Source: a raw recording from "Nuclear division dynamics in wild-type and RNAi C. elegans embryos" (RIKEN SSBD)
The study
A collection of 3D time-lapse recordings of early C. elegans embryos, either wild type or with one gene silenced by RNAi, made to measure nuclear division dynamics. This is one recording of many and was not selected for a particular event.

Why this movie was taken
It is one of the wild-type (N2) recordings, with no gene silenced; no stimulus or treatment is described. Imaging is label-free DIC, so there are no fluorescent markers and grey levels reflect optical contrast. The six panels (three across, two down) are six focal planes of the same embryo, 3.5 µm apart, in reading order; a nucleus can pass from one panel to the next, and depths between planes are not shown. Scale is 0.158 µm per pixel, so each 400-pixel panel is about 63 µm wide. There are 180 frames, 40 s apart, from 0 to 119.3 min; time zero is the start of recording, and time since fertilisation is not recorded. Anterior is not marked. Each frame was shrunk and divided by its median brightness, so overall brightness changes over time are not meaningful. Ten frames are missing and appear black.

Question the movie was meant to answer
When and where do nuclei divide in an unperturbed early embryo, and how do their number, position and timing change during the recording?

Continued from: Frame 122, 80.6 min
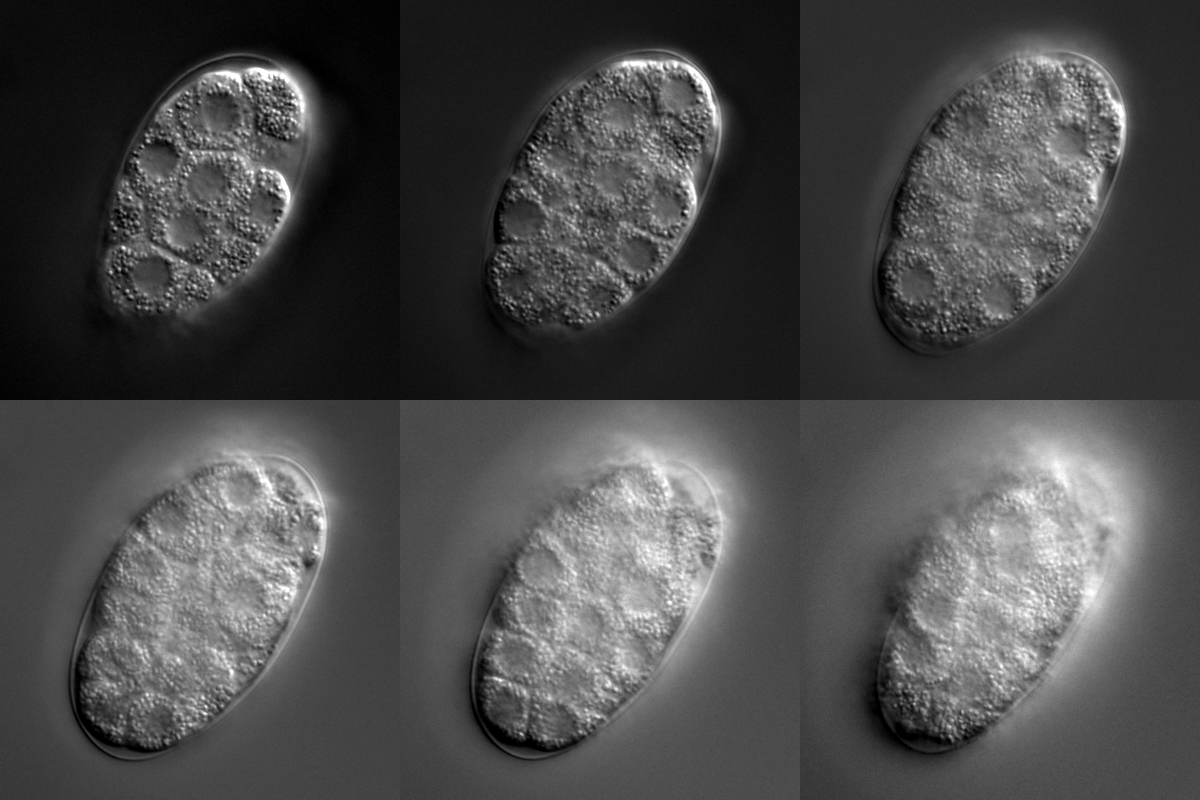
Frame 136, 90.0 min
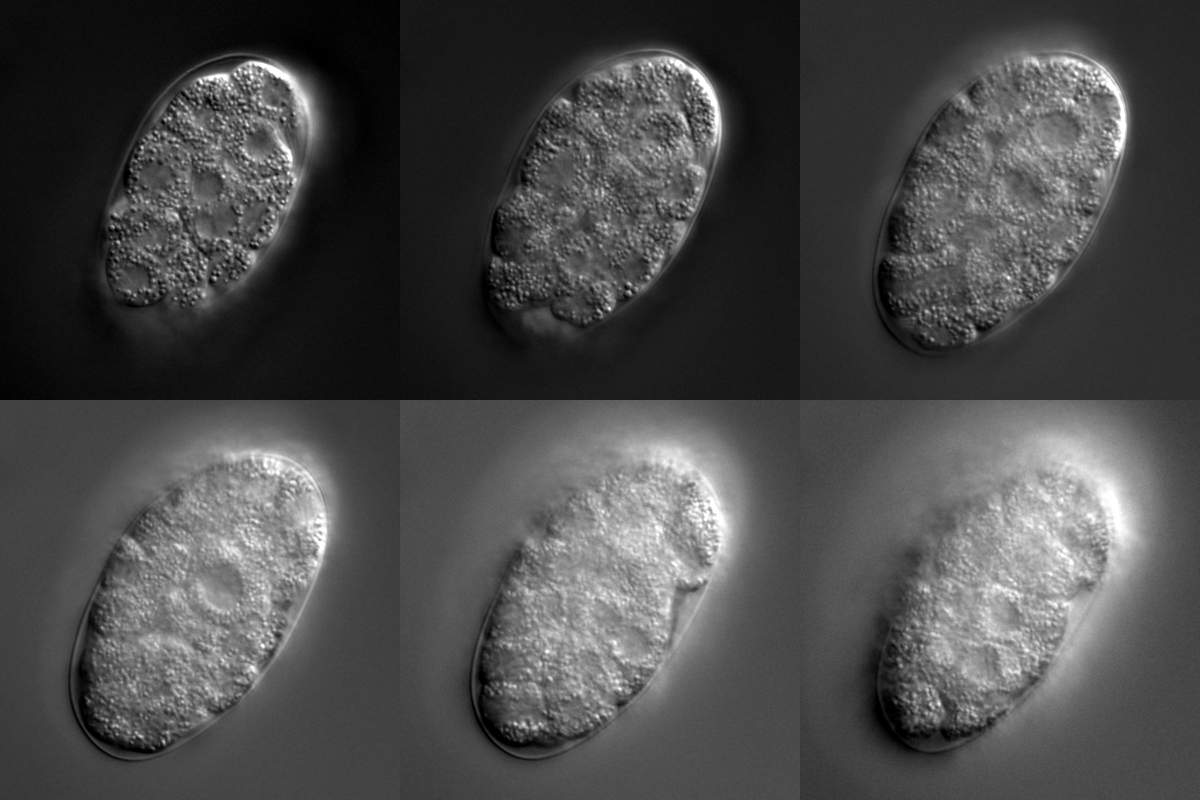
The embryo is internalising its gut precursors while it enters the fifth AB round. The two large E-daughter nuclei, which stay bounded, leave the ventral side: the anterior one (Ea) moves about 5 µm inward between 80.6 and 90.0 min while rising from the fifth plane into the fourth and third, and Ep's moves about 3 µm after 86.6. By 87–90 a gap lies at the ventral surface beside them, bordered by rounded neighbours. This fits gastrulation; in other work, contractile myosin on the exposed faces of Ea and Ep draws them in while neighbours extend over them (PMC3583717), but neither myosin nor extensions can be seen here.

C's two daughters, at the posterior, divide first. Their nuclear outlines go at about 82–83, a furrow cuts the posterior one at 84.0, and four small nuclei re-form there by about 85–86, some 24 min after C's division. Most AB nuclei stay crisp to about 87; two anterior nuclei in the first plane are lost by 88.6, and a pair in the third plane at the anterior tip by 89.3–90.0, with a notch between their cells. This comes roughly 23 min after the fourth round, so the AB cycle is still lengthening. Swelling to about 9 µm, the E nuclei are now the largest, consistent with their long interphase.

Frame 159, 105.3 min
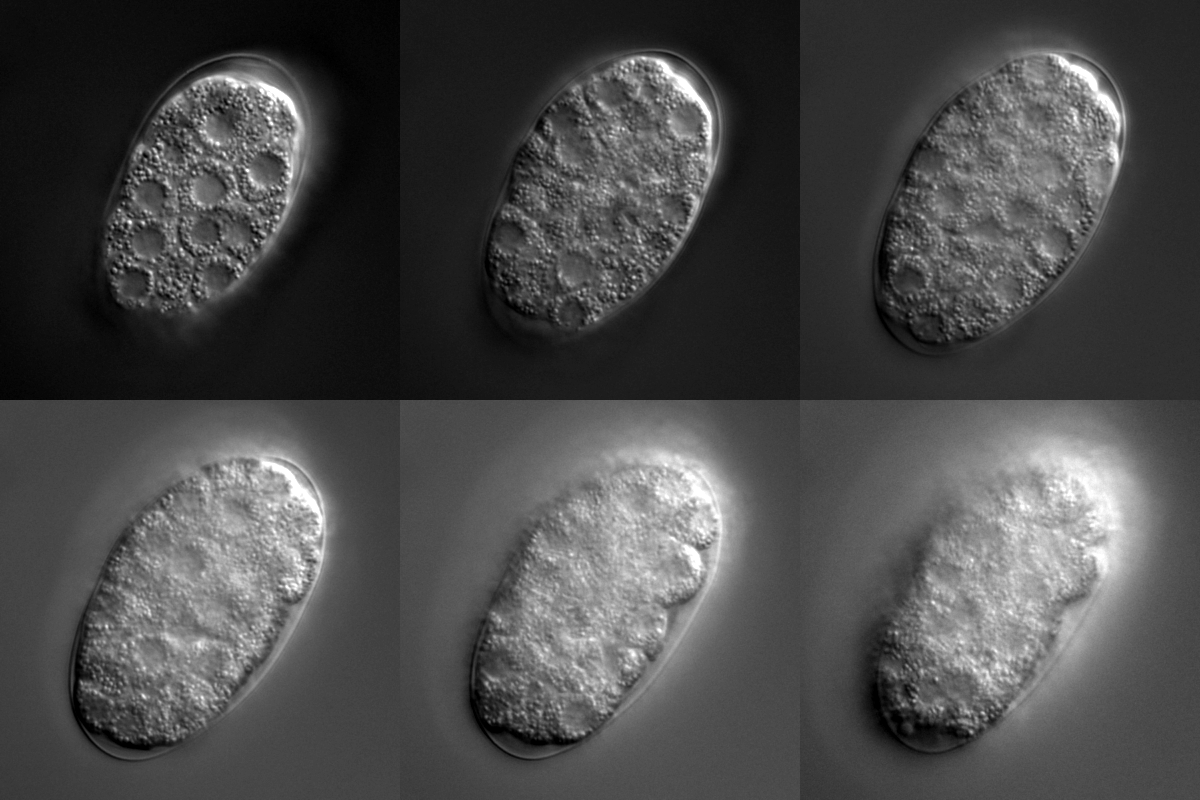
The internalised E daughters finally divide, and the rest of the embryo leaves the fifth AB round for interphase, probably with about 45–50 cells, judging partly from the usual wild-type sequence. Ea's large nucleus stretches into a clear strip at 93.3–94.0 min, Ep's loses its outline by 94.6–95.3, and smaller re-forming nuclei lie side by side in the third plane from about 96. That is roughly 38 min after E divided, against about 20 for the MS daughters and 23 for AB. In other work this delay needs WEE-1.1, raised in E by signals from P2 (PMC4152275).

In the first plane, patchy clear zones become bounded nuclei by 92.6–97.3, including those of C's granddaughters in the posterior half, and stay crisp to 105.3, fitting envelope reassembly and import. They are only about 5–6 µm across, against nearly 7 µm in the previous interphase, as expected when cleavage halves cytoplasm without growth. No sixth superficial round has begun.

At the anterior tip, the notch between rounded cells persists to about 100 min, then closes by 102.6. On the ventral side, small rounded lobes border the gap where the E cells left the surface, most clearly at 105.3, probably neighbours spreading across the gastrulation cleft.

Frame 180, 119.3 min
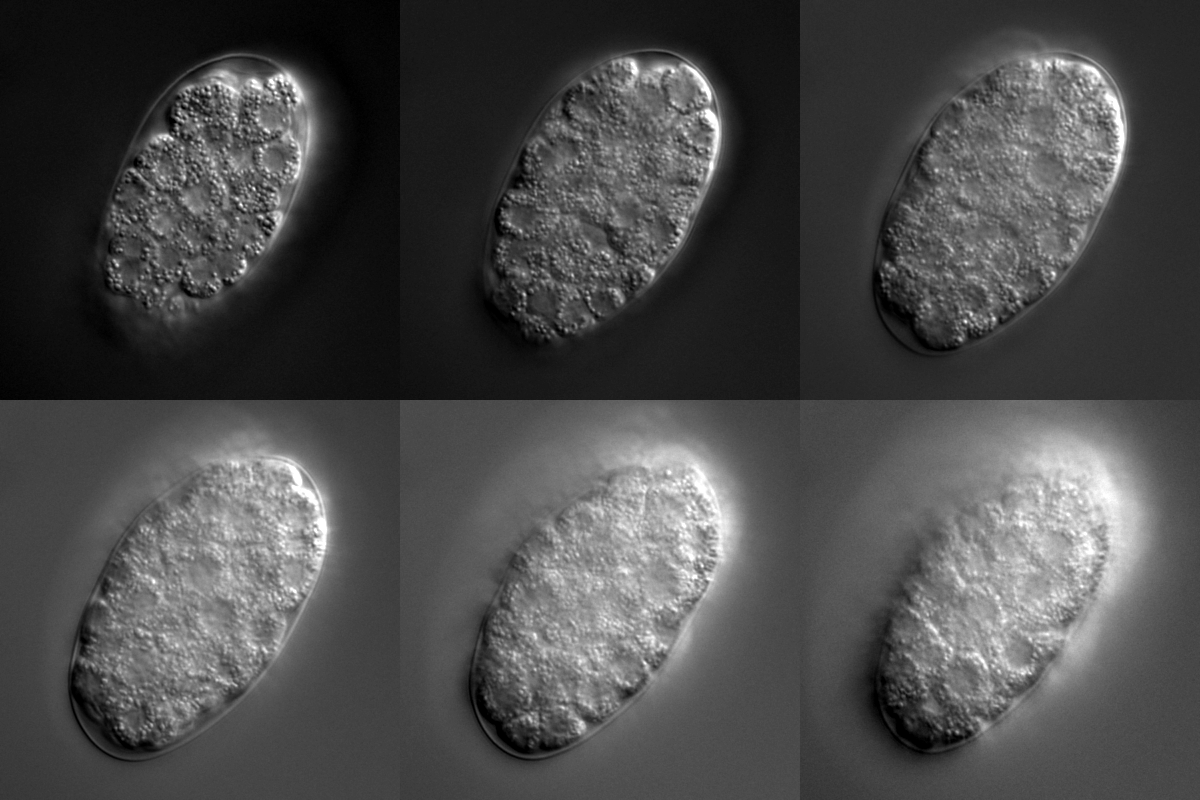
The embryo has begun another loosely synchronous round in which C's granddaughters and the sixth AB division overlap. Superficial nuclei stay large and crisp to about 109 min. Among the C cells, the nucleus nearest the embryo's middle is lost by about 111, the one nearest the posterior stretches and goes by 113.3, and a third by 116.0, about 26–31 min after they formed. Anterior superficial nuclei, probably AB, drop out over the same period, from about 111 to 117, some 23–28 min after the fifth round, so the AB cycle is probably still lengthening. By 117.3–119.3 smaller cells there hold clear zones that are probably re-forming nuclei. The spread over several minutes shows looser synchrony than in early AB rounds.

Posterior cells pull back from the shell, then bulge and round into that space by 117.3, while clefts scallop the surface, as expected from mitotic cortical tension and furrowing.

The ventral gap closes: its rounded lobes smooth out by about 108–110 min and stay flush, which fits neighbours sealing over the internalised E cells, though their contacts are not resolved. Deep inside, several bounded nuclei, probably including E descendants, persist in the third and fourth planes to about 117, so these cells remain in interphase while the surface divides.

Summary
The embryo divides a fixed volume inside its shell, and inherited polarity and contacts give its lineages different clocks. The zygote centred and turned its joined pronuclei, lost their envelopes by 2.7 min and cleaved unequally at 5.3–6.7 min into AB and smaller P1. AB cleaved at about 19 min and P1 at 21 min, giving four cells by 24 min. Future P2 touched ABp but not ABa, the contact used for APX-1–Notch signalling in other work. ABa and ABp followed near 32 min, EMS near 36 min and P2 near 39–41 min, probably producing C and smaller P3. The AB cells divided again near 48 min, giving about twelve cells, then near 65, 88–90 and probably 111–117 min. Between these rounds MS, E, C and P3 divided at about 54.5, 56, 59 and 67 min. The two E daughters then moved inward from the ventral side between about 80 and 90 min, the start of gastrulation, and divided inside at about 94–95 min. Through each cycle, nuclei reformed, swelled and lost their envelopes, while cells rounded and then flattened, probably through changing cortical tension and adhesion.

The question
The movie answers this well to about 26 cells, and roughly later. Cleavages centre on 6, 19, 21, 32, 36, 40 and 48 min, then 54–60 for MS, E and C, 65 for AB, 67 for P3, 75 for the MS daughters, 84 for the C daughters, 89 for AB and 94–95 for the E daughters. The pronuclei meet off-centre, and the first division occurs slightly posterior of the middle; AB then divides before P1, and EMS before P2. Nuclei shift from one line along the axis to a rhombus, then spread through depth and beneath the surface, until the E nuclei move to the centre. The 0.0, 21.3, 36.7, 53.3 and 90.0 min frames show key stages. The count of about 26 at 80.6 min rests on traced divisions; the later 45–50 leans on the known sequence, because planes 3.5 µm apart, scattering yolk and missing frames hinder tracing. Chromosomes are unresolved.

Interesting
First, successive AB rounds came roughly 13, 15, 18, 23 and 26 min apart, while AB interphase nuclei fell from about 9 to 5–6 µm. The E daughters broke this pattern: they waited about 38 min, with nuclei swelling to about 9 µm, while MS daughters took about 20 and C daughters about 24. Other work finds that cycle time follows cell size in the AB, MS, C and P lineages but little in E (PMC4309120), and that WEE-1.1 prolongs the E daughters' cycle (PMC4152275). I am fairly sure of all but the last AB interval. Repeating the recording in wee-1.1 mutants, and in embryos of altered size, would separate size from lineage control.

Second, the posterior lineage's delay accumulated: P1 trailed AB by about 2 min, but P2 trailed ABa and ABp by about 7. Inherited polarity differences could compound each cycle. Confidence is good, but this is one embryo; timing more embryos, with PAR or checkpoint genes silenced, would test it.

Third, nuclei changed planes together around 39–45 min, suggesting the embryo rolled inside its shell, perhaps driven by division and chiral cortical flow. Confidence is moderate, since local repacking contributes. Tracking membranes and shell landmarks in 3D, with and without compression or altered cortical flow, would separate these.

